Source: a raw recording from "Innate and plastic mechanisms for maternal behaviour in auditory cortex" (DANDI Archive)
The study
The authors imaged calcium in excitatory or inhibitory neurons of the auditory cortex of female mice while playing pure tones, recorded pup distress calls, or calls morphed to be faster or slower. They ask how much of the cortex's sensitivity to pup calls is innate, and how experience with pups and oxytocin shape it.

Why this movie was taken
It belongs to the set testing responses to calls with changed intervals between syllables. Mouse EV38 (C57BL/6) is a virgin female co-housed with a mother and litter. Left auditory cortex, in vivo, two-photon; one grey panel shows a calcium indicator (type not recorded) in excitatory neurons, brighter as calcium rises with firing. The session name (s2, r1, 61f2200_71b2600) appears to name two calls listed as prototypes; what its numbers mean is not stated. Sound times are not stored. Frames are 0.256 s apart for 59.14 s, excerpted from a longer recording (raw frames 156-389 of 820). Each is a 3-frame running mean (0.8 s), lightly smoothed, with fixed contrast, and enlarged 1.5-fold. Motion and bleaching are uncorrected, so tissue movement or focus shifts can alter brightness. No scale; orientation may be rotated or mirrored.

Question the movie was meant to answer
Do excitatory neurons change in brightness while tempo-morphed pup calls are played, and if so which cells and when?

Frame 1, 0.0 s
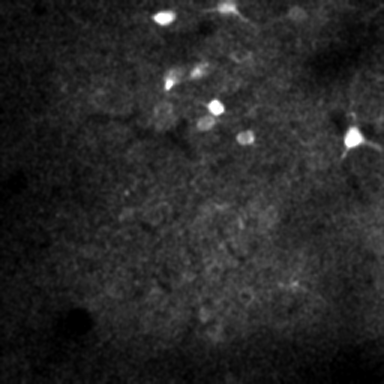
Excitatory neurons of the auditory cortex turn sound-driven synaptic input into spikes. Each burst of spikes opens voltage-gated calcium channels, calcium floods the cell body and binds the indicator, and the signal then decays over a second or more as calcium is pumped out. Pup distress calls are trains of syllables. In other work on this cortex, many interneurons carry oxytocin receptors, and oxytocin is thought to quiet them and so disinhibit the principal cells [PMC4649022]. This virgin female lives with a mother and litter, so the recording asks which of her cells respond when the syllable intervals are changed.

At this moment a few cell bodies stand out from dim neuropil, the felt of dendrites and axons that carries most local input. One large cell with several tapering dendrites looks pyramidal; a compact cell near the centre and an oval cell at the edge of the field are equally bright, and a wedge-shaped cell lies between them. The brightest somata are clipped, so further rises in them would be hidden. A single frame cannot tell whether they are in the middle of bursts or simply carry much indicator. Fainter cells, some ring-like because the indicator stays out of the nucleus, have more room to brighten. The round, dark gap is probably a blood vessel. This frame therefore sets a baseline, with no response yet demonstrated.

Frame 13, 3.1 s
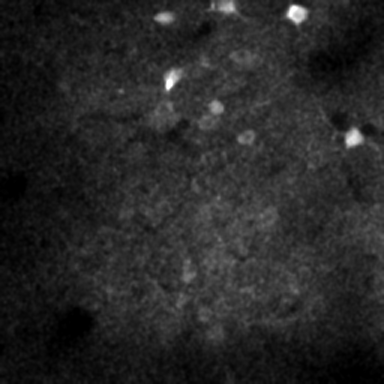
Several neurons are coming down from bursts that began before this excerpt, while one other neuron starts a burst of its own. The compact central cell loses almost half its displayed brightness by 3.1 s; the small ring-like cell beyond it, the oval cell at the edge and the pyramidal cell with its proximal dendrites dim over the same 3 s, as expected when spiking stops and pumps clear calcium off the indicator. Their clipped look at the start was therefore largely activity and not just heavy indicator.

Between 1.5 and 2.0 s a faint round cell farther along that edge brightens abruptly, peaks near 2.5 s and is still bright at 3.1 s, with its nucleus darker than its cytoplasm. Fast rise and slow fall are typical of spike-driven calcium. The wedge-shaped cell stays bright and the tissue does not shift sideways, so movement is unlikely to explain these opposite changes.

From about 2 s the neuropil also brightens slightly, by roughly 6% across the whole field. Its fibres may carry shared input at this time, although most visible somata are decaying. Without sound times, call-evoked and spontaneous bursts cannot be separated.

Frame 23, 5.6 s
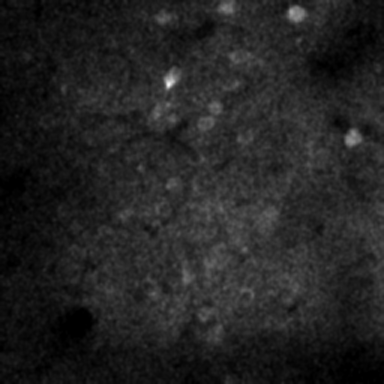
The round edge neuron that began bursting near 2 s is now quieting, and the cells already fading continue to dim. Their indicator signal falls gradually, as expected when calcium is pumped out faster than new spikes admit it. The compact central cell loses its filled look and becomes a ring, and the small ring-shaped cell beyond it almost vanishes. The wedge-shaped cell holds until about 4.4 s, then dims by about a quarter.

One small elongated cell in the lower tissue does the opposite: it climbs from about 2.6 s, peaks near 4.1–4.4 s, then fades. This probably reflects a brief burst.

The neuropil peaks with it, at about 3.6 s, and by 5.6 s has lost about 7% in every part of the field. Such a shared change suggests a weak wave of input that reached fibres widely but drove few of the visible somata; a small common change in recorded brightness is the alternative.

The tissue stays in place, the dark gaps beside the pyramidal cell keep their contrast, and the faint rings stand out mainly because brighter neighbours have dimmed. The loss of the pyramidal cell's dendrites therefore fits calcium clearance.

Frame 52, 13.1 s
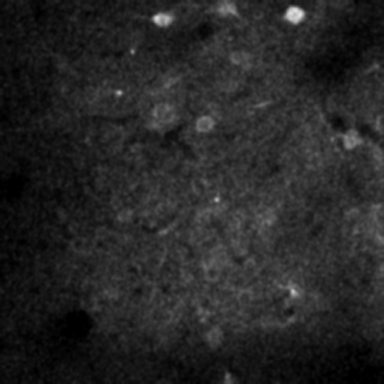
The round edge cell fires in repeated bouts: its calcium is falling at 6.9 s, jumps by 8.2 s, decays until about 10.5 s, then climbs again to 12.3 s. The wedge-shaped cell meanwhile goes nearly silent.

In the last half second of the interval several cells start together. The oval cell at the same edge, nearly invisible at 12.3 s, roughly triples in displayed brightness by 13.1 s. The branched cell between the two edge cells and the pyramidal cell begin to rise in the same few frames, and the lower central ring brightens slightly. The tissue is not moving, and cell bodies this large change little with small depth shifts, so common input is the better explanation.

Thin processes brighten earlier. A branching process beside a small dark gap flares at 11.8 s and weakens by 13.1 s, and a punctum in mid-tissue brightens near 9.5 and 12.3 s. These may be calcium events in dendrites or axons, carried by back-propagating spikes or local input, but structures this thin gain and lose brightness with a depth change of a few microns [PMC7318612], so they are weaker evidence than the somata. Without sound times, call-evoked firing remains unproven.

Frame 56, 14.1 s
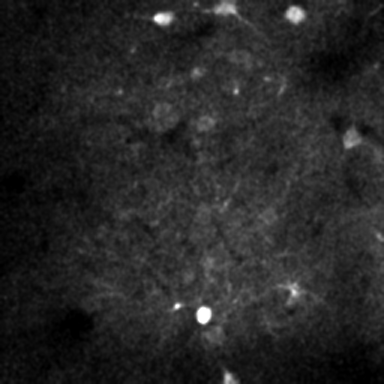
A previously silent neuron in the lower tissue fires a strong burst within a wider shared event. The round lower cell is barely distinguishable at 13.3 s, appears as a ring at 13.6 s and is saturated by 14.1 s. The dark nucleus disappears as the signal clips, so the peak calcium can't be read. The ring has its full width from the start, as expected if calcium rises throughout a cell already in the plane. Averaging three frames also slows an abrupt onset. A small process beside it brightens at almost the same time and may be its own dendrite, though no connection is visible.

Just before, the oval and branched edge cells and the pyramidal cell complete a common rise, all peaking near 13.6–13.8 s, and the neuropil brightens by about a tenth at 13.3 s. The tissue shifts by no more than a small fraction of a cell width. Puncta come and go in the upper tissue and the branching process returns at 13.3 s; such fine structures could still reflect a small change in depth.

Firing is therefore coordinated across several distant cells within about a second while most somata stay dim. Calls, a spontaneous population event or a change in arousal could each supply such common drive.

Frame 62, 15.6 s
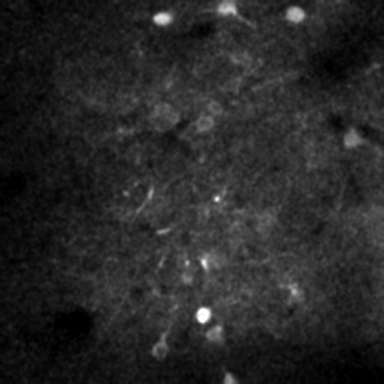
The round neuron that burst near 14 s keeps its high calcium for the next 1.5 s, either because it is still spiking or because clipping hides the start of its decay. The small process beside it fades from 14.3 s and is almost gone by 15.6 s. A thin dendrite, with more membrane per volume, should clear calcium faster than a soma, but the link is unproven and the process could have left the focal plane.

From 15.1 s a second group of structures becomes active. Several slender processes and puncta appear in mid-tissue, and a ring-shaped cell with a tapering dendrite, probably pyramidal, rises from near-invisible in the lower tissue. The branched edge cell climbs again and the neuropil brightens by about a tenth above its quiet level. The tissue is not displaced sideways and the inactive ring-shaped cells keep their shape, so a wave of shared input reaching dendrites and a few somata is plausible. The upper puncta disappear as these arrive, however, and a change of depth too small to alter the larger cells could help reveal the thinnest fibres. The new ring-shaped cell probably did gain calcium, but one rise in a dim cell is modest evidence.

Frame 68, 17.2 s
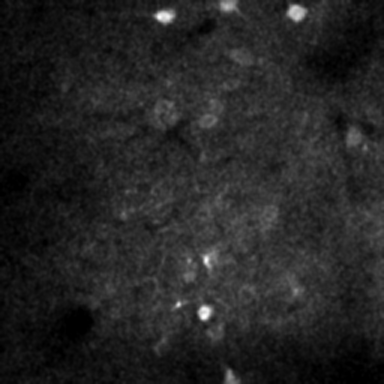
The round neuron that burst near 14 s is starting to clear its calcium. It stays close to saturation until about 16.9 s, then by 17.2 s its centre darkens, as the indicator-poor nucleus shows again once cytoplasmic signal drops. About three seconds near the ceiling suggests sustained or repeated spiking, or a peak far above the clip.

The small process beside it, nearly gone at 15.9 s, brightens again from 16.6 to 17.2 s while the soma is falling. If it belongs to this cell, its second rise would need local input or a movement of the plane, so the link to that soma is weaker. A bright punctum in the lower mid-tissue also keeps climbing to 16.9 s, whereas the ring-shaped cell with the tapering dendrite and the slender mid-tissue processes fade.

Real tissue movement begins here. From about 16.6 s the whole field drifts together, reaching roughly a tenth of a cell width by 17.2 s, and may carry some depth change with it. The late changes in thin structures are therefore the least secure.

The edge cells stay bright, with the round one giving a small extra rise near 16.4 s. The neuropil declines slightly from its level at 15.6 s.

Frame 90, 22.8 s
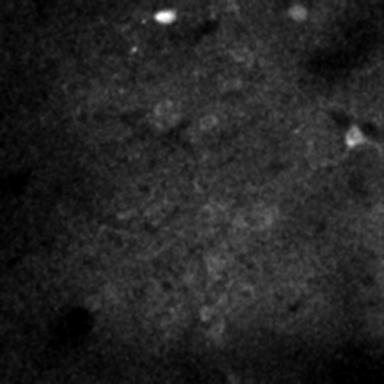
The pyramidal cell, dim for several seconds, starts a new burst. It is still faint at 22.0 s, then by 22.8 s its soma has roughly doubled in displayed brightness and its proximal dendrites show, as expected if back-propagating spikes carry calcium entry into the dendrites. The tissue is stable by then and the dark gaps beside the cell were already clear at 21.0 s, which favours calcium over refocusing.

The neuron that burst near 14 s recovers: its signal drops sharply by 18.2 s, then declines more slowly, leaving a faint soma by 22.8 s. That fits spiking having stopped and calcium being pumped out. The process beside it and the bright punctum above vanish at about the same time, but the whole field is moving then. It lurches by about a sixth of a cell width, furthest at 18.4 s, and settles back by 20 s, while the fine tissue texture also changes, so a brief depth shift probably hastens their loss.

At the edge, the oval cell fires again, jumping between 20.2 and 21.0 s to saturation, while its branched and round neighbours fade. These opposite changes show that edge cells able to rise together also fire on separate schedules. No link to calls is demonstrated.

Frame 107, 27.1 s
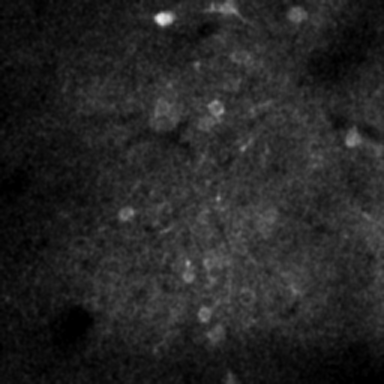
Several excitatory neurons begin to brighten together at the end of this interval, probably from shared input. The round lower neuron, faint since its earlier burst, shows a slightly brighter ring by 26.4 s, and the small soma above it rises with a bright punctum beside it. By 27.1 s the upper central cell emerges as a ring, a cell in mid-tissue stands out, and the oval and branched cells at the edge are climbing. The tissue does not drift, so the branched cell is not simply carried into view; its soma is gaining signal. New thin processes in mid-tissue are less secure, because a slight depth change could reveal them.

The pyramidal cell stays bright to 23.6 s, dims by 24.3–25.1 s, then partly recovers by 25.6 s while the oval edge cell rises with it. A brief burst followed by weaker firing, perhaps under common drive, would fit both.

The neuropil brightens by about a tenth around 25 s, in every part of the field, a second or so before most of these somata rise. It may reflect widespread subthreshold input, or a small common change in brightness. Calls could recruit these cells, but so could spontaneous activity.

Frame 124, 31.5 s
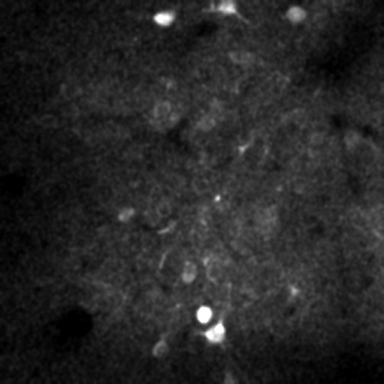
Two neighbouring neurons in the lower tissue fire strongly at nearly the same time, after a wider shared burst elsewhere. Between 27.1 and 28.2 s the oval, branched and round cells at the edge and the upper central cell all reach a peak, then decay over one to two seconds at fixed positions. That time course is what spike-driven calcium should give, and four cells sharing it points to common input.

Near 30 s a second group follows: the mid-tissue cell and the cell with a tapering dendrite peak at 30.2 s and fade, while the oval and branched edge cells rise again by 30.7 s.

In the lower tissue the pyramidal-looking neighbour begins rising at 30.7 s. The round neuron that fired near 14 s holds a faint ring until about 31.0 s, then saturates by 31.5 s within much the same outline, hiding its nucleus. Short dendrites of the neighbour appear as calcium spreads or back-propagating spikes enter them. Both cells were already in view and the tissue is still, so spiking explains this better than refocusing.

The neuropil rises with the last pair by nearly a tenth. These groups could reflect successive calls or spontaneous events.

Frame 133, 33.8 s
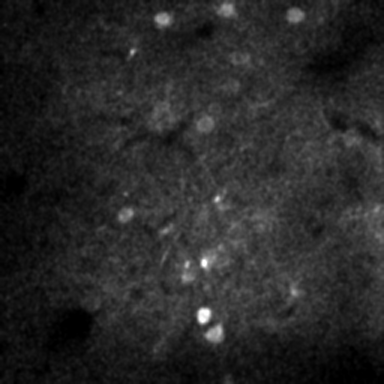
The two neighbouring neurons that burst together near 31 s are now clearing calcium, but at different rates. The pyramidal-looking one fades steadily from about 32.3 s and loses its dendrites, while the round one stays clipped to 33.3 s, its nucleus beginning to show at 33.8 s. The round cell probably peaked higher or kept spiking longer, so shared onset need not mean equal drive. At the edge, the oval cell also falls below saturation.

The branching process beside the small dark gap flares again at 31.7–32.3 s, revealing a curved fibre, and dims by 32.8 s. This repeat at the same place makes a local calcium event more plausible, though refocusing remains possible.

By 33.8 s another shared event is under way. Two puncta brighten abruptly beside the lower ring-shaped cells, the mid-tissue cell returns, the lower central ring strengthens, and the neuropil brightens by nearly a tenth from 32.3 s in every part of the field. Dendrites receiving input or invaded by back-propagating spikes would brighten this way. The tissue is not displaced sideways and inactive cells hold their shape, so depth is a weaker explanation for the somata than for the thin fibres. What drives the event cannot be read from the movie.

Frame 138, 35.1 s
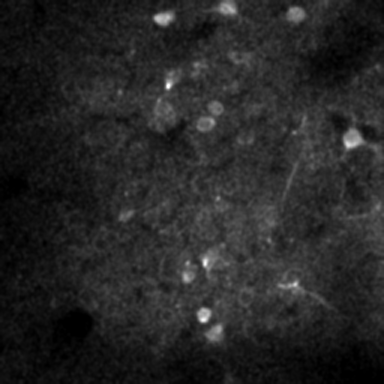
A shared burst recruits several distant neurons between 34.6 and 35.1 s, while the two lower neurons that burst near 31 s keep clearing calcium. The pyramidal cell almost doubles in displayed brightness within this half second and its dendrites appear; the wedge-shaped cell, silent since the opening, flares as a bright tapered soma; the upper central cell returns as a ring beside the lower one; and the oval and branched edge cells climb. These somata lie far apart and rise almost together, while the field stays within a small fraction of a cell width of its usual position. Common synaptic input therefore explains them better than brain movement.

Thin structures change too. A long process emerges in mid-tissue, and near the small dark gap a process appears with a shape different from the earlier branching flares. Calcium in another dendrite or axon would do this, but so would a slight depth shift, to which fine fibres are far more sensitive than cell bodies.

The neuropil reaches a peak about 14% above its quiet level at 34.0 s, before most of these somata rise, then falls. Input may reach fibres widely before it drives selected cells to spike. The missing sound times leave call-evoked and spontaneous drive open.

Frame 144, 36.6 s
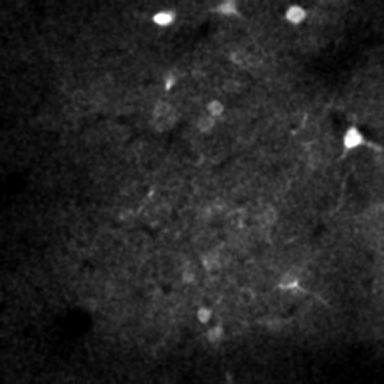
The pyramidal cell fires a sustained burst. Its soma climbs from 34.8 s, clips by about 35.8 s and stays clipped to 36.6 s within much the same outline. A winding process below it, probably one of its dendrites although a gap separates them, brightens by 35.3 s, peaks at 35.8 s, then loses more than half of that gain by 36.6 s while the soma holds. Back-propagating spikes do open calcium channels in dendrites of such cells [PMC8979587], and a thin dendrite should clear calcium faster than a soma. The same fibre was faintly visible at 16.1 s with the soma dim, however, so its membership of this cell is not certain.

At the edge, the oval and round cells brighten over the same second, and the upper central cell strengthens, whereas the wedge-shaped cell peaks at 35.6 s and is already dimming. The cells thus share an onset but not a duration, as expected if common input meets different thresholds or different amounts of later spiking.

The field stays still through these changes. Fine processes replace one another in mid-tissue, and these alone may owe something to depth. The two neurons that burst near 31 s keep clearing calcium, and the neuropil does not rise further.

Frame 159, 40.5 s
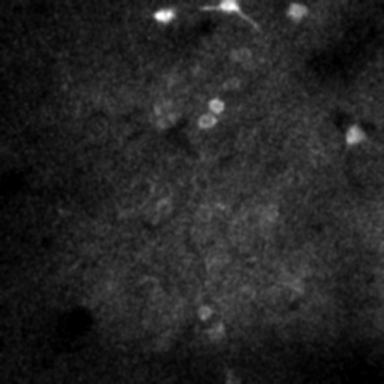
The branched cell at the edge fires a strong burst, on top of calcium that was still raised from earlier events. It is moderately dim until 38.9 s, then its soma and two dendrites brighten by 39.4 s and are bright by 39.9 s, as expected if back-propagating spikes open calcium channels in the dendrites. The tissue is still at that moment; it begins to drift toward that edge only after about 40 s.

The upper and lower central cells brighten over the same second, the upper one more than doubling in displayed brightness from 38.4 to 39.9 s, and the oval edge cell recovers with them. Three or four separate cells starting together again suggest shared input, although light from the bright upper cell may add to its touching neighbour. Puncta and short processes come and go in mid-tissue between 37.4 and 38.4 s, and these are less secure.

The pyramidal cell steadily clears calcium from its clipped peak, its dendrites fading before its soma, which fits faster dendritic clearance. The round edge cell dims too. The neuropil shows little change, so the recruitment is selective, and its link to calls remains unproven.

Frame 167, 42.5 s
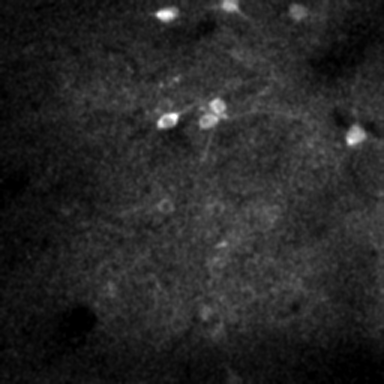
A neuron just across from the two central cells probably fires a burst while the tissue is moving. Two faint, touching somata mark that place until 41.7 s. By 42.2 s one of them is a bright soma with a dark nucleus and a thin dendrite, brighter still by 42.5 s. Spike-driven calcium could rise this fast and enter the dendrite. In the same half second the upper and lower central cells and the pyramidal cell brighten, and the neuropil rises by about a tenth, so shared input is plausible.

Movement is a real competitor here. The whole field begins to drift at about 40.2 s, is displaced by about a sixth of a cell width at 42 s, and its fine texture departs from its usual pattern, which suggests some change of depth. A long curved fibre, a descending process and a mid-tissue ring appear together during this excursion, and they are the most likely to have been carried into the plane. The lower central ring, which brightens and sharpens with them, is also ambiguous.

Before this, both central cells had dimmed smoothly after their rise near 39.5 s, as expected from calcium clearance. The branched edge cell clears too: its soma falls below saturation and its dendrites fade, although the drift carries it partly out of the field.

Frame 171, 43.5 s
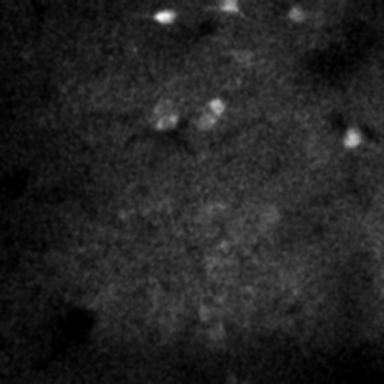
The tissue slides back to its usual position, so some of this fading says little about firing. The field is still displaced by about an eighth of a cell width at 42.8 s and has almost fully returned by 43.5 s. The long curved fibre is nearly gone by 42.8 s and the mid-tissue ring by 43.0 s, while the descending process lingers to about 43.3 s. The lower central ring rises and falls within about a second, in step with this excursion, so most of its change is probably movement.

The neuron across from the central cells dims just as fast and loses its dendrite by 43.0 s. Calcium clearance after a burst may contribute, but its arrival and departure with the displaced structures leave its firing less secure. The soma touching it keeps a steady faint glow throughout; it is a separate neighbour that did not take part.

The upper central cell behaves differently. It peaks near 42.8 s, after the movement has begun to reverse, and decays gradually, which favours a real burst. The oval edge cell, near saturation through the movement, dips only slightly by 43.5 s, so its calcium probably remains high. The neuropil falls back from its rise at 42.2 s.

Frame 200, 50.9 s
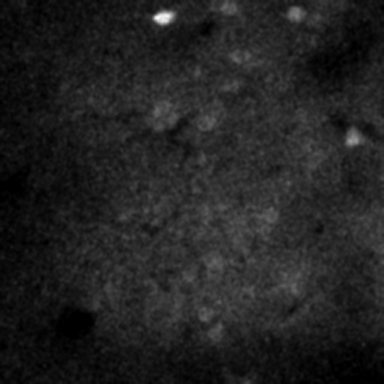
The pyramidal cell and the oval edge cell fire together. Both are below their recent peaks at 46.1 s, then both jump to their brightest by 47.1 s, and the pyramidal cell's dendrites light up as back-propagating spikes would predict. The tissue is still and the dark gap beside this cell is clear before and after, so refocusing explains the rise poorly. Its dendrites fade by 48.4 s while the soma dims more slowly to 50.9 s, fitting a short burst and faster dendritic clearance.

The oval cell follows a different course: it stays near saturation to 48.4 s, dips near 49.2 s and fires again by 50.2 s. The round edge cell brightens at 48.1 s, and a small cell near the wedge-shaped one rises with the pyramidal cell at 46.6 s and again at 48.6 s. The pyramidal, oval and round cells also rose close together near 36 s. Recurring shared input is plausible, but the oval cell fires so often that some coincidence is expected, and call-evoked and spontaneous drive remain inseparable.

The upper central cell and the branched edge cell fade by 46.1 s and do not recover, as expected from clearance without new spiking. The small process beside the round lower neuron brightens alone from 47.9 to 49 s, with that soma quiet. The neuropil rises only a few percent near 47.6 s.

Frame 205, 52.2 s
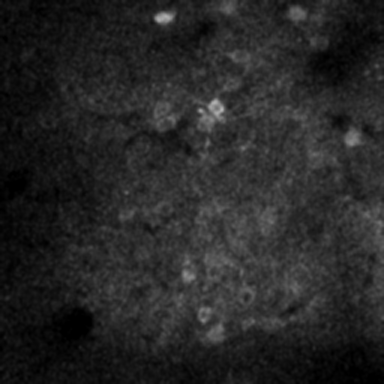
The upper central cell fires a burst as part of a shared event. It is nearly invisible until 51.7 s, appears as a ring with a dark nucleus at 52.0 s, and is much brighter by 52.2 s, with short processes and puncta around it. It occupies the same place as the upper central cell that was bright at the opening and near 39.9 s. Its gain far exceeds that of its touching lower neighbour, and the tissue has not moved, so spike-driven calcium explains it better than refocusing.

Other cells begin to rise with it. The small soma in the lower tissue brightens, the round lower neuron and its neighbour regain faint rings, and fine processes appear in mid-tissue. The neuropil is brightening across the field at the same moment, so input is probably arriving widely and driving a few cells harder than the rest. The faint processes may owe something to depth, and some of the lower central cell's small gain may be light from its neighbour.

The oval edge cell falls below saturation over about a second and the pyramidal cell dims slightly. Both are probably clearing calcium after earlier bursts. Firing thus moves from one set of cells to another, and without sound times the cause stays open.

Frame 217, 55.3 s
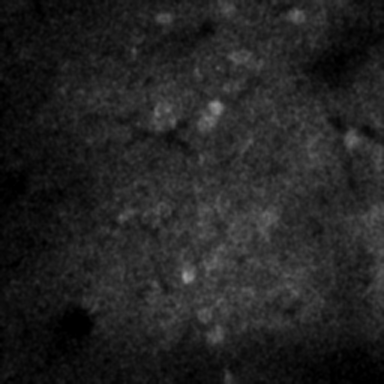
The upper central cell completes its burst and clears its calcium. It peaks near 52.7–53.0 s, then dims step by step to 55.3 s at a fixed position, losing half its gain in about 2 s, while the lower central cell touching it changes little. That contrast, in still tissue, is what a calcium decay should look like; the dark nucleus is filled in near the peak because the whole soma is close to clipping.

It does not fire alone. The small lower-tissue soma climbs over the same half second and stays bright until nearly 55 s, longer than the punctum against it, so the punctum may be a dendrite that clears faster or a separate process. A mid-tissue cell brightens by 52.7 s and fades by about 54.3 s. The neuropil peaks at about 12% above its quiet level near 52.7 s and falls back by 55.3 s. Several cells and the neuropil sharing one onset point to common input.

Long fibres flash into view at 52.7 s and are mostly gone by 53.3 s, and a thin process shows along the dark gap beside the pyramidal cell from 53.3 s without its soma brightening. Either could be a fibre of another cell, or a slight depth change.

The oval edge cell keeps dimming, consistent with clearance after its last burst.

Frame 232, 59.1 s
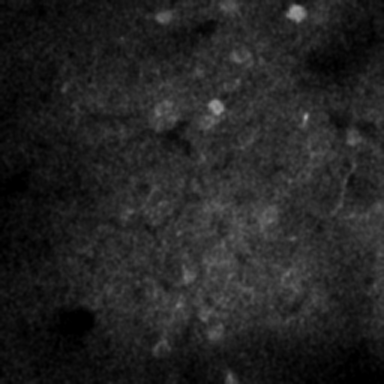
Two neurons at the edge, the oval cell and the round cell, fire together. Both are dim at 55.8 s and bright by 56.6 s, then decay at fixed positions, the oval one faster. The branched cell between them rises only slightly, and the tissue is still, so common drive fits better than refocusing, whether calls or spontaneous input supplied it. A small cell near the wedge-shaped one and a cell cut by the opposite edge of the field start within the same second, the small cell rising again to a peak near 57.3 s.

The upper central cell finishes clearing its calcium by about 57 s, then fires again: it is rising at 58.1 s, bright by 58.6 s and dimming by 59.1 s, while the lower central cell touching it stays nearly flat.

By 59.1 s a punctum, a lower ring and a winding fibre below the pyramidal cell appear while that cell's soma stays dim. This fibre lies where one brightened during the pyramidal cell's burst near 36 s. Its visibility without somatic firing means it may belong to another neuron, carry local dendritic calcium, or have come into the plane.

The neuropil changes only a few percent here. The movie ends with sparse bursts, sometimes shared, but none demonstrably call-evoked.

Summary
Excitatory neurons turn input into spikes; spikes admit calcium, which is then pumped out. Here firing is sparse but partly coordinated. At 0.0 s the pyramidal cell, the upper central cell and the oval edge cell are bright, then fade over seconds. Several distant cells then start together within about a second near 13, 27, 35, 39.5, 52 and 56 s. These coincidences exceed what the same bursts give when each cell's timing is shuffled. A round lower neuron saturates at 14.1 s and again, with its pyramidal-looking neighbour, near 31 s. The pyramidal cell bursts near 36 and 47 s. The upper central cell bursts near 27.6, 39.7, 42.8, 53 and 58.5 s.

The neuropil brightens by about 8–14% across the field near 3.6, 13, 15.6, 25, 31.5, 34, 42 and 53 s, mostly around these shared events. It may reflect widespread input, though a small common change in recorded brightness is not excluded.

The tissue clearly moves only at about 16.6–20 s and 40–43.5 s. Elsewhere sideways movement is negligible, so somatic rises are mostly calcium; thin processes remain sensitive to small depth changes.

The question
Partly answered. Individual excitatory neurons clearly change in brightness, and some do so together, but the movie cannot show that calls cause this, because sound times are missing. The best evidence for firing is the round lower neuron at 14.1 and 31.5 s, the pyramidal cell at 35.8–36.6 and 47.1 s, the edge cells near 27.6 and 56.6 s, and the upper central cell's rise at 52–53 s and decay over the next 2 s, all in nearly still tissue. The neuron across from the central cells at 42.5 s is less secure, because the tissue was moving. The shared events could be call responses, spontaneous population events or changes of arousal, and tempo preference cannot be judged. Aligning motion-corrected traces to sound onsets across repeats would answer it.

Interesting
1. Cells join shared events in recurring partnerships. The oval and branched edge cells tend to rise together, as do the wedge-shaped and pyramidal cells, and both tendencies recur in a second recording of the same field during morphed calls. The link between the pyramidal and oval cells, seen here near 36 and 47 s, does not recur clearly there. Stable partnerships could reflect shared inputs; in other work a small set of auditory-cortex cells keeps correlated activity over days [PMC6968873]. Confidence is moderate for co-firing, low for cause, as the bursts are few. Test the correlations across all 820 frames, in silence and during sound.

2. The round lower neuron bursts strongly at 14 s without a comparable burst in its neighbour, yet both fire near 31 s, and the round one then clears more slowly. In the second recording the round neuron again bursts repeatedly while its neighbour barely changes. Neighbours may share some inputs but differ in threshold, tuning or calcium buffering. Confidence is moderate to high for the difference, low for cause. Paired recordings or repeated tempo-varied calls would test it.

3. The neuropil rises around many of the shared somatic events and at 25 and 34 s seems to lead them. Neuropil signal pools many axons and dendrites and in visual cortex is coherent over at least 200 µm [PMC5519560], so it may report common input before selected cells reach threshold. Confidence is moderate for the rises, low for their order, and the link to firing was not seen in the second recording. Sound times, pupil and movement records and a calcium-independent marker would separate calls, arousal and motion.

